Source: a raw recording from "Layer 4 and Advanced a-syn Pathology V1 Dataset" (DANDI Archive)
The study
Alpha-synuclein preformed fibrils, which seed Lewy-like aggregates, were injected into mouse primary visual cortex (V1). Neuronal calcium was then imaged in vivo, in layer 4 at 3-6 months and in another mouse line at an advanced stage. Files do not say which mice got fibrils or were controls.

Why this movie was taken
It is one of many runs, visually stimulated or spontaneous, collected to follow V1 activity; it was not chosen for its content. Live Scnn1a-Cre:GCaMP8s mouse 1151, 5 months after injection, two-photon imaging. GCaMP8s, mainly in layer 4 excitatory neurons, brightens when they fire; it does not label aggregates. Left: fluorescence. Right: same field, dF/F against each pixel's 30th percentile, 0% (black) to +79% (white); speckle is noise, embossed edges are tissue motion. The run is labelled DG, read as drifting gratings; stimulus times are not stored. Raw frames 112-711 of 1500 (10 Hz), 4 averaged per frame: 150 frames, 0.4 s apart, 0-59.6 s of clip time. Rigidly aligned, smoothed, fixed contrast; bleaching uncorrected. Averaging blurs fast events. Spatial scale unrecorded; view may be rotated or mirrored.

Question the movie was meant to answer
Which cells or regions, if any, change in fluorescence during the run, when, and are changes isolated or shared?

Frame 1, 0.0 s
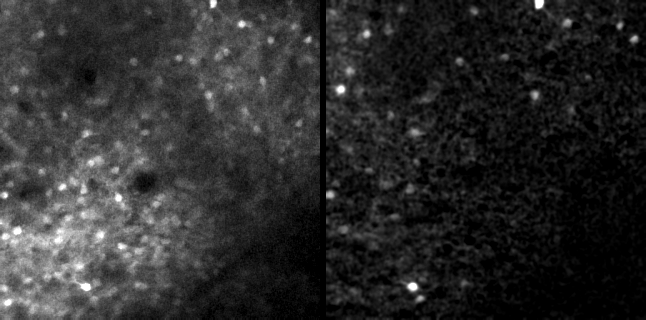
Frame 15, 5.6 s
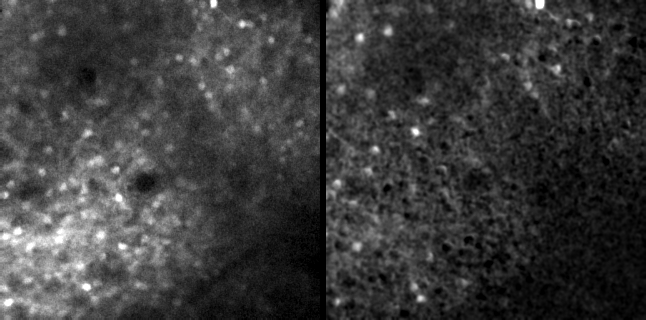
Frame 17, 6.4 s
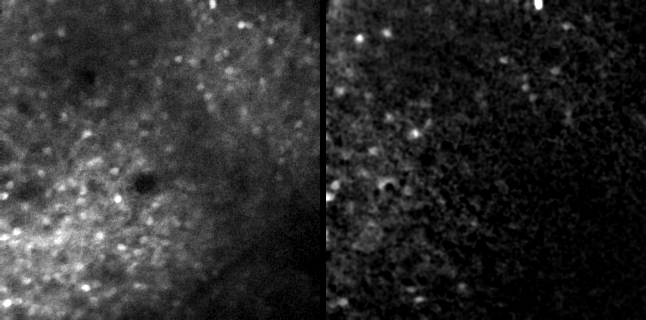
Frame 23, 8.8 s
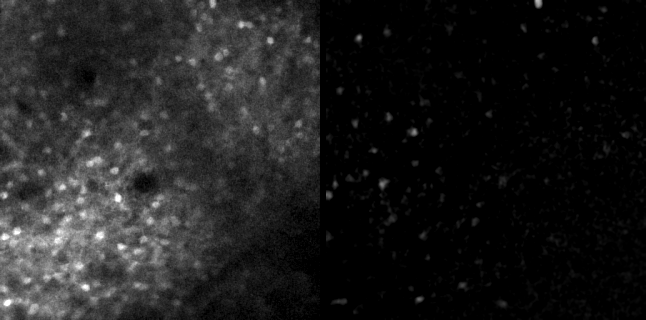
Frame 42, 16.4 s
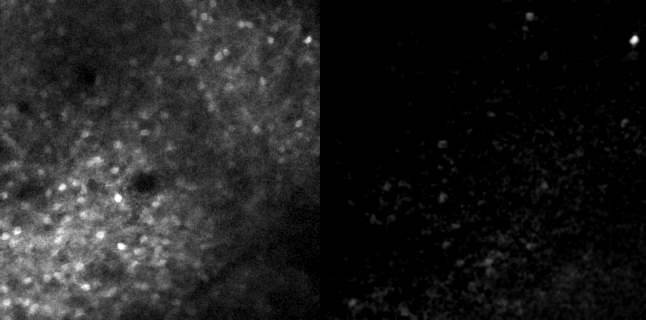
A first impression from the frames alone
Several layer 4 neurons active in the first 9 s return together near the end: a slowly recurring population pattern. Seen: the border-cut dense-patch soma treated as a newcomer at 59.2 s lies where a soma is raised from 0.0 to 8.8 s. It is not evident in the sampled frames from about 10 to 50 s and is back from about 52.4 s. The angular upper-margin soma is raised at 0-8.8 s and again at about 52.8-57.6 s. The edge neuron is silent from about 11 s to the mid-30s and strongest from 54.8 s. The deep sparse-area neuron is raised near 6, 38 and 57.6 s. The outer-border neuron mainly fills the middle, although it also returns at 37 and 59 s. Inference: one ensemble may be re-engaged after roughly 48-52 s. That is about 12-13 of the 4 s intervals between neuropil peaks, so a repeating stimulus list is one explanation. A slow change of brain state is another, and slow axial drift that returns to the starting plane is a serious third. One recurrence cannot establish a period.

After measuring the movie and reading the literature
Some visual cortex neurons dim together, brighten separately
In one minute-long recording, 13 of 401 measured spots, mostly nerve cells, are bright at the start and again at the end; 11 of these 13 dim within the same 1.6 seconds but brighten again at scattered times, and whether firing, tissue movement or both causes this cannot be settled here.

What could not be tested comes first: there is no running or pupil record, stimulus log, z-stack or full-length run. The cause is therefore inferred.

The observation holds. Thirteen of 401 ROIs are raised at both ends of the minute, where 1.6 would be expected. Ten of 353 remain when the frame border is excluded (1.3 expected). The named edge, border and angular cells are among them, and the outer-border cell does the opposite. Nineteen of 32 early ROIs do not meet the return criterion. The windows were chosen from the data, and the circular-shift null is not exceeded, although its wraparound makes it unsuitable.

One new detail survives its test. Eleven of 13 returners dim within 8.4-10.0 s, more tightly than any of 433 surrogates, but brighten at scattered times from 29.6 to 52 s. The dimming follows a lateral tissue shift at 5.6-8.4 s. Arousal could do this, and so could tissue settling.

For a change in firing: fast fluctuation relative to soma contrast halves in returners during the quiet period and is flat in stable cells; about half of high-contrast somata barely change; and the return does not retrace the fall. Against: the fluctuation test is weak for mid-active cells and gives the same sign in rec_16238904, where I suspect displacement. The heavy-tailed changes are no help, because simulated blur produces them too. Background far from changing cells also follows a related trajectory. I cannot separate firing from displacement and put firing only modestly ahead.

Processing: averaging four frames and 2D smoothing would not create a slow return, and I worked from the fluorescence panel rather than the displayed dF/F. Projection is not involved, but a single plane cannot separate depth from activity. Rigid alignment fills border columns and may exaggerate the border soma's last jump. Excerpting 60 of 150 s leaves one event, and its ends set the comparison.

The proposed 48-52 s repeat is not supported as a period. A weak 52 s maximum exists, but overlap with the start is about as large at 40-49 s, and the same-mouse run has no peak there. Of five other movies, one shows a clear population return, and it is the displacement-confounded one.

The record does not report this and no source paper was found. The nearest opened paper, PMC8376248, already shows recurring V1 ensembles. What is left is a single layer 4 example of unknown cause.

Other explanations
1. Focal or tissue displacement as main cause (about 35%).
For: background texture follows the cells; the fall follows a lateral shift; in rec_16238904 background and cell matrices agree at r=0.93 and somata broadly change.
Against: many somata stable; path not retraced; vessel-shadow area and position show no clear change, a weak test; fluctuation fraction changes. A tilted or multi-axis shift need not retrace, so this is not excluded.

2. Repeating stimulus list of 48-52 s (about 10%).
For: 4.0 s neuropil rhythm; local similarity maximum near 52 s and high-passed bumps at 48.4 and 51.6 s, z=2.9; replay-like tilt in the corner block.
Against: overlap with 0-9 s is already 7 ROIs (0.9 expected) at 40-49 s, against 8 (1.0 expected) at 50.8-59.6 s under the same baseline rule, so no particular lag stands out; rec_16238904 keeps rising to 58 s; other lags (32 s) score higher by z. Only two or three trial pairs exist at that lag.

3. Chance overlap of slow traces (about 5%). Tests above argue against it, but the windows were chosen from the data.

4. Fibril pathology: cannot tell; injection status is unrecorded.

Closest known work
Nearest opened: PMC8376248 (passages), two-photon V1 layer 2/3 ensembles that recur from minutes to weeks. Same: a subset of V1 neurons active together again. Differs: layer 2/3, repeated sessions. Left as new: only one layer 4 example with a synchronous fall and scattered return, cause unknown.

PMC9481246 (passages): behavioural state alters similarity of mouse visual population responses. Differs: spikes with behaviour records.

PMC7318612 (passages): z-motion artefacts in mouse V1; says somata change relatively little over a few microns. Differs: synapses.

PMC8643497 (passages): striatal fibril seeding, layer 2/3 somatosensory hyperactivity. Differs: area, layer, no recurrence.

PMC6971207 (passages): Scnn1a layer 4 responses fall with familiar stimuli. Differs: no slow return.

PMC5766587 (abstract only): slow anti-correlated ensembles in isolated somatosensory cortex.

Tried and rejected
- Circular-shift null: not exceeded, but wraparound inflates long-lag similarity; replaced by mirrored phase-randomised surrogates.
- Kurtosis of soma changes as evidence against defocus: withdrawn, simulated blur gives 11.
- Fluctuation fraction as proof of firing: downgraded, same sign in rec_16238904.
- Fixed 48-52 s lag: window scan shows no special late window.
- Sub-pixel lateral shift as sole cause: residuals within about 0.5 px, and changes are centred on somata.
- Vessel-shadow gauge: no clear change, weak.
- Trial-lag fast similarity: inconclusive (0.123 at 12, 0.145 at 13, 0.144 at 3).
- Raw texture/cell correlation 0.75: inflated by shared lag structure; corrected 0.55.

